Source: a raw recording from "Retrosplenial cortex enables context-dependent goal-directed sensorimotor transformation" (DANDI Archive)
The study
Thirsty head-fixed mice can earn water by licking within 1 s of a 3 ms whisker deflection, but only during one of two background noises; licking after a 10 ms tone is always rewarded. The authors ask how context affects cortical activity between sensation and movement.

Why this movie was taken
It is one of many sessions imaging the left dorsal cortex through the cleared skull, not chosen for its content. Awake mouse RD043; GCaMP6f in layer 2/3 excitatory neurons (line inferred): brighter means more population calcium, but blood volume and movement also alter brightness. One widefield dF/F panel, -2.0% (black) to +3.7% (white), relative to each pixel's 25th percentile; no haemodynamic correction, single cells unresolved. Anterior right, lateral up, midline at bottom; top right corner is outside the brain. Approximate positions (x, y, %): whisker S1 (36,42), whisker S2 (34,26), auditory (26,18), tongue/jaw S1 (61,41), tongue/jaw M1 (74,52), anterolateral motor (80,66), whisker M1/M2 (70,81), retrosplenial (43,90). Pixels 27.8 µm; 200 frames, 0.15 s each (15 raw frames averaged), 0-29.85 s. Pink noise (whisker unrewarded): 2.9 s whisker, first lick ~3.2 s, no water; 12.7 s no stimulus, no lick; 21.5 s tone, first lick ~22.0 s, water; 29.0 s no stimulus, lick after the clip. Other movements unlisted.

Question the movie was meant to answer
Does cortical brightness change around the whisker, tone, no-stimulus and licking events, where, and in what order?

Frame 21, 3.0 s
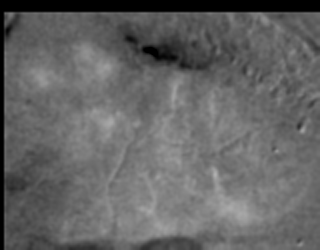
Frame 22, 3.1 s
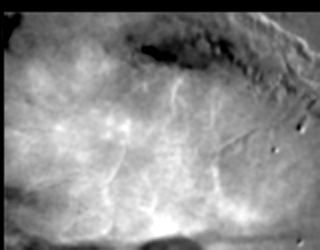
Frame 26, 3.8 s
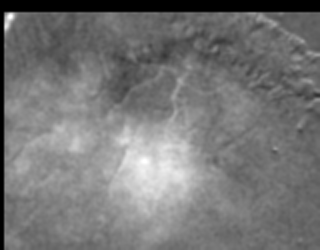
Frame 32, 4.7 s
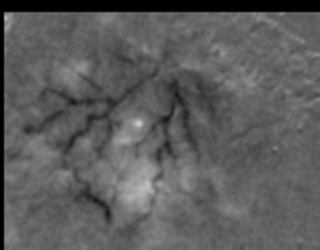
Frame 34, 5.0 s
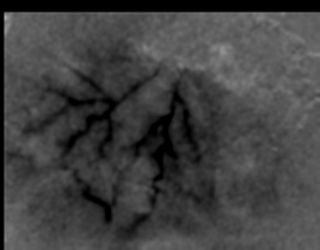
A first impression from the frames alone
Movement-linked brain displacement starts before the whisker stimulus, so the unrewarded lick may come from a movement already under way. Frames: at about 2.5 s, before the 2.9 s deflection, the lateral vessel is already a dark streak that was absent at 1.7 s. Limb/posterior cortex also brightened at about 2.0-2.5 s. The same streak deepens strongly at 3.0-3.3 s, when the mouse licks. A similar shift with broad brightening comes at 28.5 s, before the 29.0 s no-stimulus event that is followed by a lick. A strong perioral burst without shift precedes the tone lick. The 12.7 s trial without a lick follows a limb burst that was fading, with no comparable displacement. Inference: pre-event motor or arousal state, not only the cue, may set whether the mouse licks, so a fast 'whisker-evoked' lick in the unrewarded context could be a coincident movement bout. Four events cannot establish this.

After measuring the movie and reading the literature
Small movement ended before tap; lick shift followed
A brief small brain shift and a burst of cortical activity occurred about one second before the whisker tap, but the shift had reversed before the tap, and in all six trials with a lick after a tap the large shift appeared only afterwards; whether the tap caused this particular lick cannot be told from the movie.

What cannot be settled first: whether this unrewarded lick was triggered by the whisker or coincided with it. That needs face and paw video or many trials, and neither is here. What can be tested is the reader's step: that a displacement seen before the deflection was the start of the lick movement. It was not supported.

Displacement was separated from brightness by using the relief that skull and tissue edges show outside cortex. Relative to rest at 0.75-1.65 s it jumps to a quarter of lick size at 1.80 s, fades by 2.40 s, and is 0.00-0.04 at 2.55-2.85 s; then 0.40 at 3.00 s and 1.00 at 3.15 s. Injected shifts of 0.05 were recovered. The limb burst peaks near 2.1 s and is over by 2.85 s. The streak stays dark as a residual; within that region a second displacement template stays slightly raised (0.13-0.17, SD 0.09), so a small local edge shift is not excluded.

Across six clips, 6 of 6 whisker-lick trials show no large rim change in the preceding 0.6 s and one starting 0.1-0.4 s after. The same occurs in 1 of 5 no-lick whisker trials and in the single no-stimulus trial with a lick in the window. Since trials are labelled by the lick and require a lick-free start, this shows order, not cause. An apparent lead of whisker S1/S2 did not survive: 8 of 22 uncued onsets exceed it. The better argument is from the paper: 32% licking to unrewarded whisker deflections against 4% with no stimulus.

Movement in the 2 s before does not mark licking: 3 of 11 lick-labelled events, 6 of 9 no-lick events (p=0.17). In the same mouse's other session, a no-lick whisker trial was preceded by displacement and two lick events by stillness. Both no-stimulus events licked after the clip had a preceding shift, which is the part of the reader's idea left standing, at n=2.

Could processing produce this? The 25th-percentile baseline and fixed display scale set whether the streak looks dark or bright, but not the one-frame step or skull-edge relief. Averaging to 0.15 s limits order to one frame; three events straddle it. No motion or blood correction was applied, so brightness near the edge is part displacement. The 30 s excerpts may have been chosen for events.

The source paper already relates pre-stimulus posture and movement to licking, and related work finds licks predicted 30 ms after the deflection in still trials. Nothing new in biology remains.

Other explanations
R1: lick belongs to a movement bout already under way at 2.5 s (the reader). For: streak dark; streak-region second template 0.13-0.17 at 2.40-2.85 s. Against: corner displacement at 0.00-0.04 with 0.05 detectable; limb signal falling to 0.19; 6 of 6 whisker licks preceded by 0.6 s without displacement. About 7%.
R2: a new spontaneous bout began by coincidence just after 2.9 s. For: uncued displacements are common (22 isolated onsets in five GCaMP clips); the no-stimulus lick has the same sequence; no sensory signature separates them. Against: 4% v 32% lick rates in the paper. About 15%.
R3: the 1.8 s movement marks an aroused state that biases licking. For: the paper finds a more open jaw and more posterior whiskers before licks; both no-stimulus events licked after the clip had a preceding shift. Against: 6 of 9 no-lick events also had one. Not excluded, 15%, can coexist with a trigger.
R4: streak is blood volume alone. For: persists after displacement, follows a slow decline. Against: single-frame step at 1.80 s together with skull-edge relief.
R5: noise or display scaling. Excluded at 1.80 s (about 8 quiet SDs; injection control).

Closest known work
Nearest: PMC13313688 (source, opened): same task and mice; relates pre-stimulus posture and movement to licking by face video across sessions. Left as new: only that image displacement in the raw frames can show movement, in six clips; it adds no new biology.
PMC13346651 (opened, keyword passages): context whisker task; wM2 activity within 30 ms after the deflection predicts licks in hits and false alarms, in trials without whisker or jaw movement in the prior 200 ms. Same: movement before the cue treated as a confound. Differs: electrophysiology, brief tone context.
PMC11016285 (opened, keyword passages): arousal and uninstructed movement before the stimulus predict performance states. Differs: slow states, visual/auditory discrimination, no brain displacement.
PMC9671502, PMC5088187 (abstract openings only): activity before self-initiated action; pupil and choice.

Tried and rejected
Whisker S1/S2 lead as a sensory signature: rejected, overlaps uncued onsets (8 of 22 exceed the main trial), despite looking distinctive among four hand-picked frames, where the 1.95 s burst already had a similar ratio (1.17). Onset alignment as proof of triggering: rejected because trials are labelled by the lick itself; chance rates for a random time were 0.08-0.19 per trial. Raw corner contrast missed the 1.8 s event; template fit found it. Frame-to-frame energy and a two-component version detect the visible lick displacements. Limb range or maximum in the 2 s before did not separate outcomes (p=0.20, 0.82). Nominal p=0.04 for maximum displacement is in the opposite direction, uncorrected and pooled, so not claimed. Movement began in the frame straddling the event in one tone-lick (RD057, 9.8 s) and two no-lick events (GFP 11.9 s, RD045 28.3 s), where before and after cannot be separated. Searches on brain motion found nothing closely relevant.

